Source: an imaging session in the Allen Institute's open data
# A motor cortex neuron that kept its own pace while other cells stirred after reward

For half an hour, one neuron in a mouse's motor cortex decided whether the animal would drink. It burst 7.8 times a minute before it was given this job and 7.7 times a minute while doing it. Seventy rewards left no detectable mark on its average activity. The mouse's success still fell, and later became perfect, apparently because the cell's fluorescence faded and the experimenter eventually lowered the bar.

Other cells in the same field did follow the task. They carried almost no information about the bursts that earned the water, but many became more active in the seconds after the water came. And because this mouse often left the spout untouched for seconds, the session separates three events that could otherwise blur together: the reward becoming available, drinking it, and what follows.

## The circuit and the task

Layer 2/3 of primary motor cortex is a network of interconnected, mostly excitatory neurons. It combines sensory and thalamic input with input from other cortical areas, and feeds the deeper cells that send commands toward the body. A brain–computer interface asks whether reward can single out one member of this network and change its firing.

The mouse was a head-fixed female, four and a half months old, whose excitatory neurons made the calcium indicator GCaMP6m. A two-photon microscope imaged the top of layer 2/3, 125 µm deep, about 19 times a second. The cells also carried a light-gated channel, but no photostimulation was recorded in this session.

Each trial began with the spout withdrawing and, 0.4 s later, a tone. Whenever the chosen cell, the conditioned neuron, was brighter than a threshold, the spout stepped toward the mouth, faster for a brighter signal. The rig followed the cell by about 0.1 s. Covering 6 mm, normally 11 steps, within 10 s made a hit, and the next lick released water. The rig then waited for the neuron to be quiet before starting again. After 2.3 minutes of spontaneous activity the mouse ran 142 trials in 31 minutes, with 72 hits and 70 rewards.

Mice usually learn this quickly. In a study of the same task, the conditioned neuron's activity rose within 40 trials by an average of about a quarter of its standard deviation, while most surrounding cells changed little (Daie and colleagues, bioRxiv preprint, 2026). That study deliberately chose very active cells with weak responses to trial onset, so this neuron may be atypical too. How much practice this mouse had on earlier days is not recorded.

The experimenter outlined 27 patches of tissue. One was the conditioned neuron. Two showed almost no calcium transients but changed sharply with licking, and serve here as gauges of tissue motion. The remaining 24 are called the other cells, although a few faint ones may be mostly neuropil, the surrounding mesh of axons and dendrites. Activity is given as percent above each cell's slowly changing baseline brightness. Chance means the same measurement made with the trial times shifted against the traces. Shaded bands around traces are standard errors.

## 1. The conditioned neuron held steady while its light faded

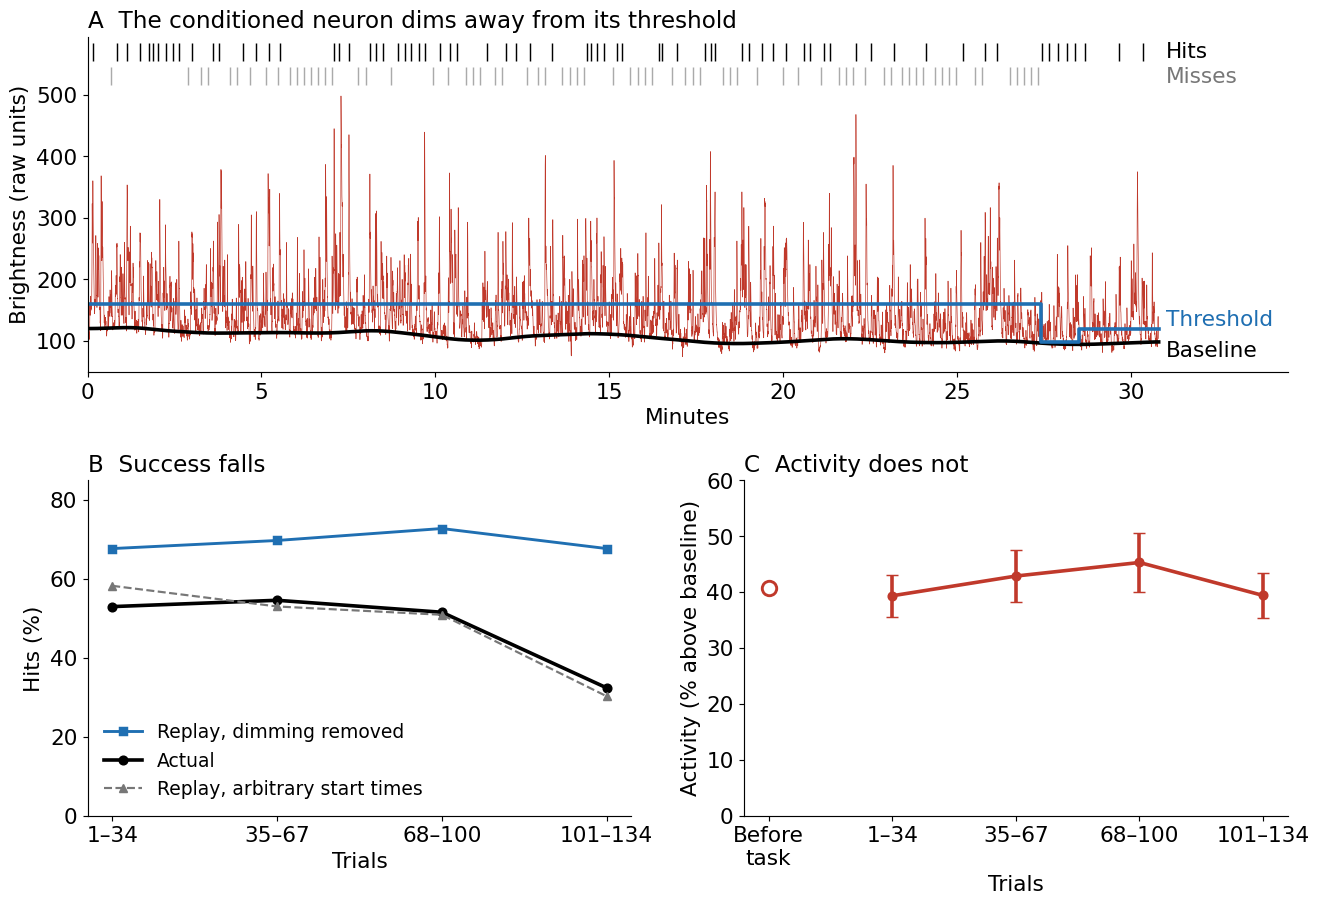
The threshold stayed fixed for the first 134 trials. Across the four quarters of that period the mouse hit on 53%, 55%, 52% and 32% of trials. The downward trend (p = 0.02) leans on an unusually good first ten trials (p = 0.22 without them). The conditioned neuron showed no such decline. Its activity averaged 39%, 43%, 45% and 39% above baseline, against 41% before the task. The change from first to last quarter was zero, with a 95% interval of about 10 points either way. That excludes a large lasting gain. The published average gain, though, would be only about 13 points in this cell, near the limit of what one session can detect.

What changed was brightness. The cell's baseline fell by 18% in 27 minutes. All 27 patches dimmed, by a median of 22%, which points to bleaching or an optical change such as drifting focus. Since the rig read raw brightness, the neuron at first had to rise 33% above baseline to move the spout, and by the end 63%.

Replaying the cell's recorded signal through a model of the spout, tuned to this session, reproduces the outcome of 126 of the 134 trials. With the signal scaled back up to its starting brightness, the same activity earns 93 hits instead of 64, and success stays between 68% and 73% in every quarter. For the last eight trials the experimenter lowered the threshold, at first almost to the cell's resting brightness, which more than made up for the fading. All eight were hits, although the neuron was no more active. Under the old threshold the replay gives one.

Dimming does not explain every swing. The mouse hit on nine of its first ten trials and only 13 of the next 30, too early for much fading, so that opening was probably a lucky run of bursts. But the late decline and the final recovery need no change in the neuron at all. One guess is that fading also hindered learning, since any small gain in firing would have been cancelled before it could pay off.

## 2. Trial onset gave the neuron a nudge that won no detectable extra water

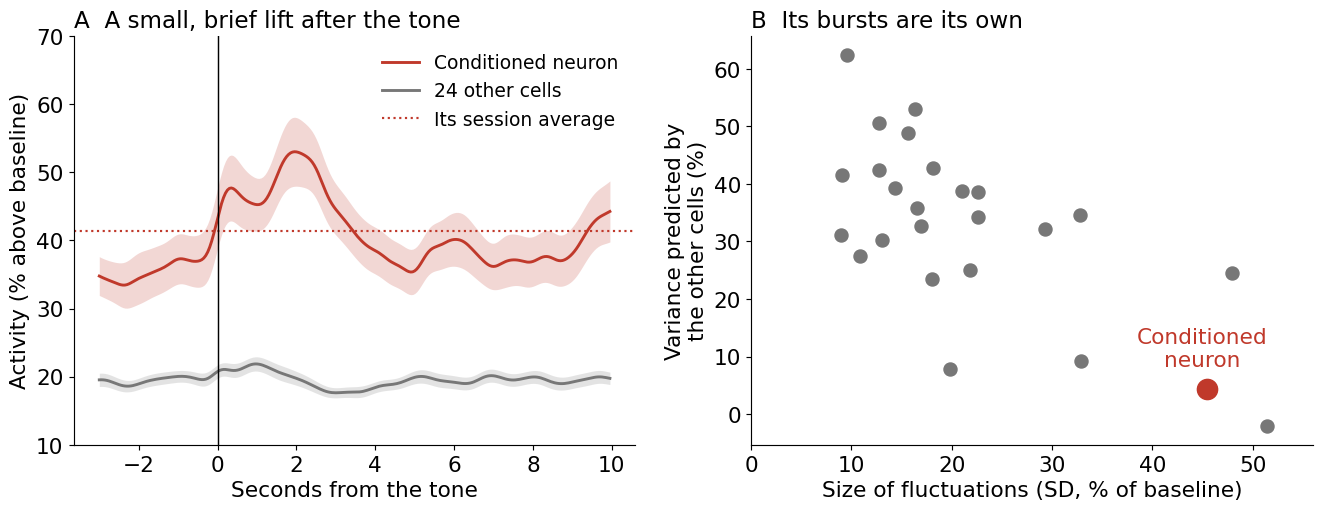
A neuron could serve the task without firing more, by saving its bursts for the right moment. This one did so only slightly. In the three seconds after the tone it averaged 49% above baseline, against 41% by chance (p = 0.02). For the remaining seven seconds it averaged 39%. The lift also appeared after misses, so it was not simply a rebound from drinking or from the rig's wait for quiet.

Over a ten-second window the nudge made no detectable difference. With trial times shifted arbitrarily against the cell's activity, the replay yields 62 hits (95% range 53 to 71), against the real 64. Hits came when a burst happened to fall within the window. In a typical hit, 7 of the 11 steps were made in the last two seconds.

A few results lean toward weak learning. The lift after the tone was clear in the second half of the session (52% against 42%, p = 0.004) and not in the first. The median time to bring the spout in fell from 5.8 to 4.1 s. However, neither difference between the halves was itself significant (p = 0.39 and 0.26). Activity in trials 31 to 40 was 14 points above that in the first ten, but this too was within chance (p = 0.2) and did not last. The cell's pre-task activity, dimmed to match, would have won about 41% of trials against the actual 48%, but that estimate rests on a very short recording.

The neuron therefore seems to receive some input tied to trial onset, perhaps from the sound, the moving spout or a movement the mouse makes in response. That input accounted for little of its firing.

## 3. The bursts that earned water were private to the cell

Taken together, the 24 other cells predicted only 4% of the conditioned neuron's fluctuations in held-out stretches of the recording. For a typical other cell, the rest of the group predicted 34%. No single cell correlated with the conditioned neuron above about 0.2. By design, that one neuron accounted for most of the variation in the spout's stepping (73%). All 24 others together accounted for 2%.

This independence was there before the task. The neuron's correlation with the population average was 0.12 beforehand, and 0.17 and 0.21 in the two halves of the task, compared with about 0.5 for a typical cell. No group of partners formed around it among the cells sampled.

The neuron was not cut off from the common signal, though. In absolute terms its shared fluctuation was as large as that of the others, about 9% of baseline against 8%. It stood apart because large bursts of its own rode on top, and three other cells were about as unpredictable. Much of what the rest shared may be motion or neuropil. With the gauges and the faintest patches allowed for, the typical cell's 34% fell to about 12%.

Neither a general rise in arousal nor a shaking image would readily single out one cell this way. The bursts may come from inputs that the sampled cells do not receive, or from the neuron's own excitability. In rat motor cortex, neurons weakly coupled to the population are the ones most closely tied to body movement (Kells and colleagues, Nature Communications, 2019). This neuron might likewise have been following some unrecorded movement.

## 4. One cell marked the spout's arrival, and another was active during the wait

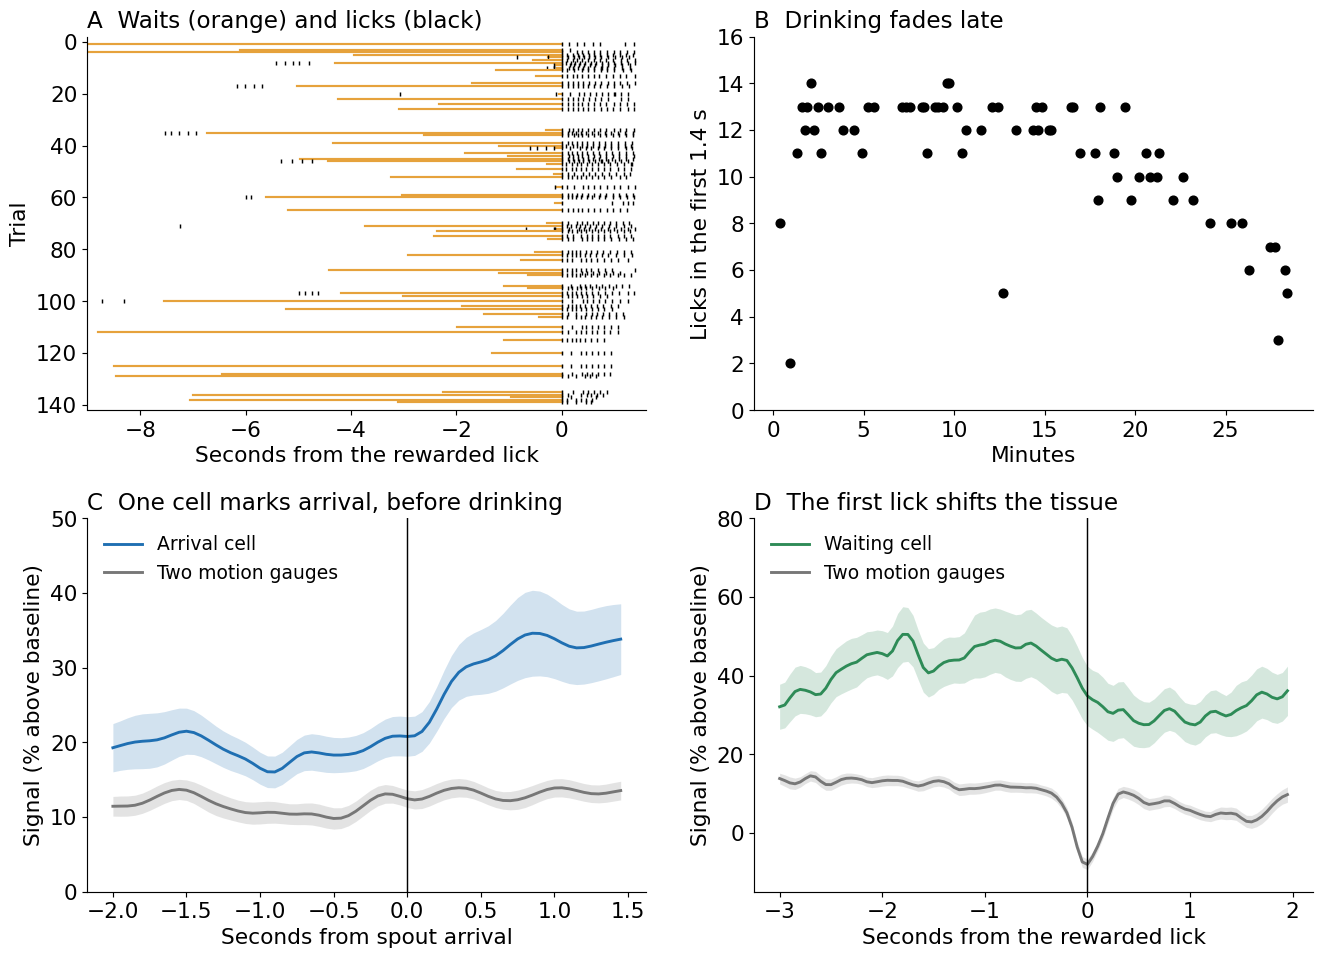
The mouse was slow to collect. Over the first 69 rewards, the median delay from spout arrival to the rewarded lick was 2.3 s. It licked within half a second on 15 trials and took more than three seconds on 29. No sound announced arrival, so the animal presumably had to sense the spout's position. On some trials it licked just too early, got nothing and then paused.

The 39 waits longer than 1.5 s show the circuit with water available and the tongue not yet on the spout. One of the 24 cells responded clearly to arrival, rising on 24 of these waits. On average it rose by 14 points (p < 0.001), reaching half its peak in about 0.25 s. The response survived allowance for motion and neuropil, and remained on the 31 trials with no lick near arrival. The cell was not merely following the conditioned neuron: after 109 bursts that did not bring the spout in, it fell slightly. Touch on the whiskers or face, or a movement toward the spout, is a likely source.

Later in the wait the population split. In the second or so before the lick, three cells were above their usual level and six below, leaving the average unchanged. The pattern repeated between the first and second halves of these trials (correlation about 0.6). The most convincing of the three stood 47% above baseline late in the wait, against its usual 31%. The other two owed most of their rise to three trials, and resembled each other enough that they may be parts of one cell.

This could be a held posture or preparation to lick, but motion is a serious rival for the smaller changes. At the first lick the two gauges dimmed by 17% and 21%, a dip seen on 67 of 69 rewards. They largely rebounded within half a second but stayed 5% to 8% dim while licking continued. Licking is known to move the brain under the microscope (Ryan and colleagues, Journal of Physiology, 2020). The waiting pattern reversed at the first lick. The gauges were steady during the wait itself, yet a slow tissue shift could still contribute to the six dimmed cells. Abrupt changes at the lick cannot be trusted as firing.

## 5. The network's main response came in the seconds after the water

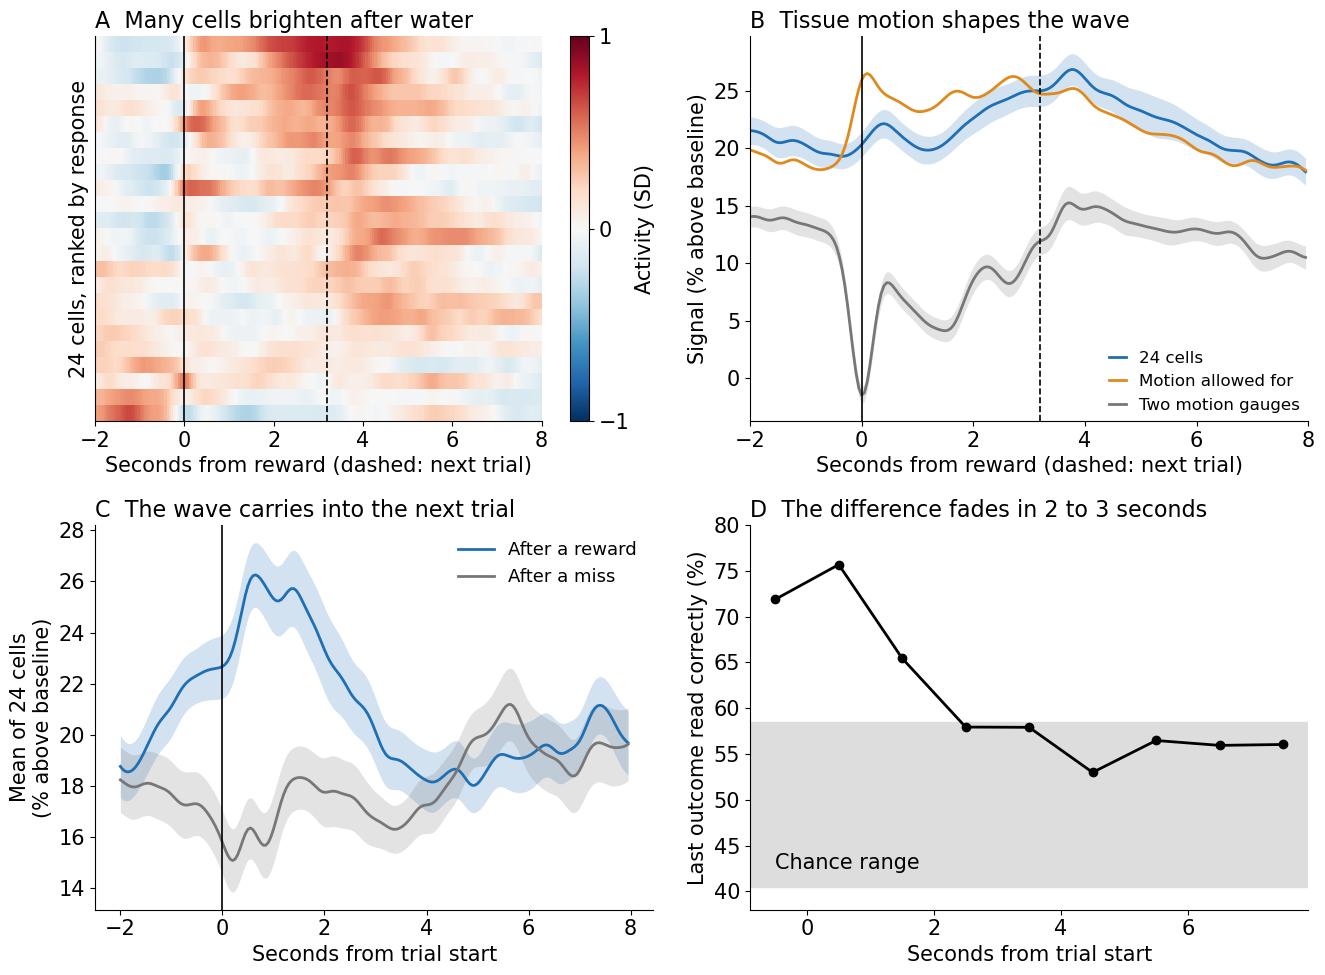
While the mouse licked at full speed, 0.5 to 1.5 s after water, the other cells produced calcium transients at their ordinary rate: 3.6 per cell per minute, against 3.8 by chance. Between 1.5 and 4.5 s after water the rate rose to 5.2, nearly 40% above chance (p < 0.001).

From 2.5 to 4.5 s the population stood 25% above baseline, against 19% by chance, and 17 of the 24 cells were significantly raised. All 17 remained so after allowing for the motion gauges. Roughly 11 remained after also removing the signal of the faintest patches as a stand-in for neuropil, the count depending on which patches were used. The conditioned neuron did not join this wave, averaging 33% against its usual 41%, a dip within the range of chance.

The next trial usually began 3.2 s after the water, so that window mixes two events. The restart did not launch the wave. In the second before the earliest restart the population was already at 24% and eight cells were raised, seven of which survived allowance for both motion and neuropil. The crest at about 3.8 s, however, came just after the spout withdrew. The gauges brightened with it, and allowing for them flattened it.

The wave's onset is uncertain for a similar reason. With the gauges' dimming during licking allowed for, 12 cells rather than four were already raised while the mouse drank, although that allowance may overcorrect.

The wave may accompany the end of drinking, when the mouse swallows, shifts its paws or resettles. In favour of this, it rose earlier when lick bouts were short. Against it, short bouts clustered late in the session, and the relation was no longer significant once tissue motion was allowed for. The firm result is that seven or eight cells, and possibly twice as many, were more active two to three seconds after reward. Whether they represent the outcome or the movements that follow it cannot be decided without video.

## 6. Each trial opened with a brief trace of the last

After a reward, 12 of the 24 cells rose further as the next trial began. After a miss, none did. The tone alone was thus a poor stimulus for these cells. The extra rise is fragile, since only four cells kept it after allowing for motion, and the population average did not. Much of it may be tissue shifting as the spout was pulled away from the mouth.

The overall difference between the two starts was more robust. In a trial's first second, the population revealed whether the previous trial had been rewarded on about three quarters of held-out trials, where chance rarely exceeded 60%. One randomly chosen cell gave 61% on average, four gave 66% and eight gave 68%. The cells largely repeated one message, since their plain average, or the best single cell, gave about 70%. The motion gauges alone gave 51%, and the cells still gave 67% with both motion and the neuropil stand-in removed.

By two to three seconds into the trial the readout had fallen into the chance range. Given that calcium signals outlast spikes, this looks like the tail of the post-reward wave more than a stored memory. It had no visible consequence either. The mouse hit on 48% of trials after a reward and 46% after a miss, and population activity around trial onset did not reliably predict the coming outcome (58% correct, p = 0.07).

## 7. Licking faded, but the wave did not

In the last third of the session the mouse cut its lick bouts short. It made a median of 13 licks in the first 1.4 s during the first 100 trials, 9 during the next 34, and 6 during the following five. In the final three trials it took 22 s to collect one reward and left the other two untouched, though the spout's travel was shifted by 1 mm for the last two. Satiety is the natural explanation, although the amount actually swallowed was not measured.

The post-reward wave did not adapt. It averaged 24% above baseline in the first half of the session and 26% in the second, with no trend across rewards (rank correlation 0.02). Its size therefore tracked neither the number of licks nor, apparently, the mouse's eagerness for water. That fits a signal tied to finishing a drink better than one reporting how much the drink was worth. The conditioned neuron also kept bursting at seven to eight times a minute as licking waned, a hint that its activity owed little to effort.

## What this session suggests

In this small, hand-picked sample from one mouse, a single neuron supplied the bursts that brought water, one cell registered the spout's arrival, and a larger group became active after the reward. The task reached the local network, but it did not measurably strengthen the cell that mattered.

Timing offers a possible reason, and it is only a guess. Reinforcement is generally thought to act on synapses that were active shortly before the reward. Here water came a median of more than two seconds after the decisive burst. Meanwhile the neuron already won about half the trials at its spontaneous pace, and fading light steadily devalued each burst. One session cannot rank these obstacles. It does show that post-reward activity in the local network, together with full control over the reward, does not guarantee a measurable change in a neuron.

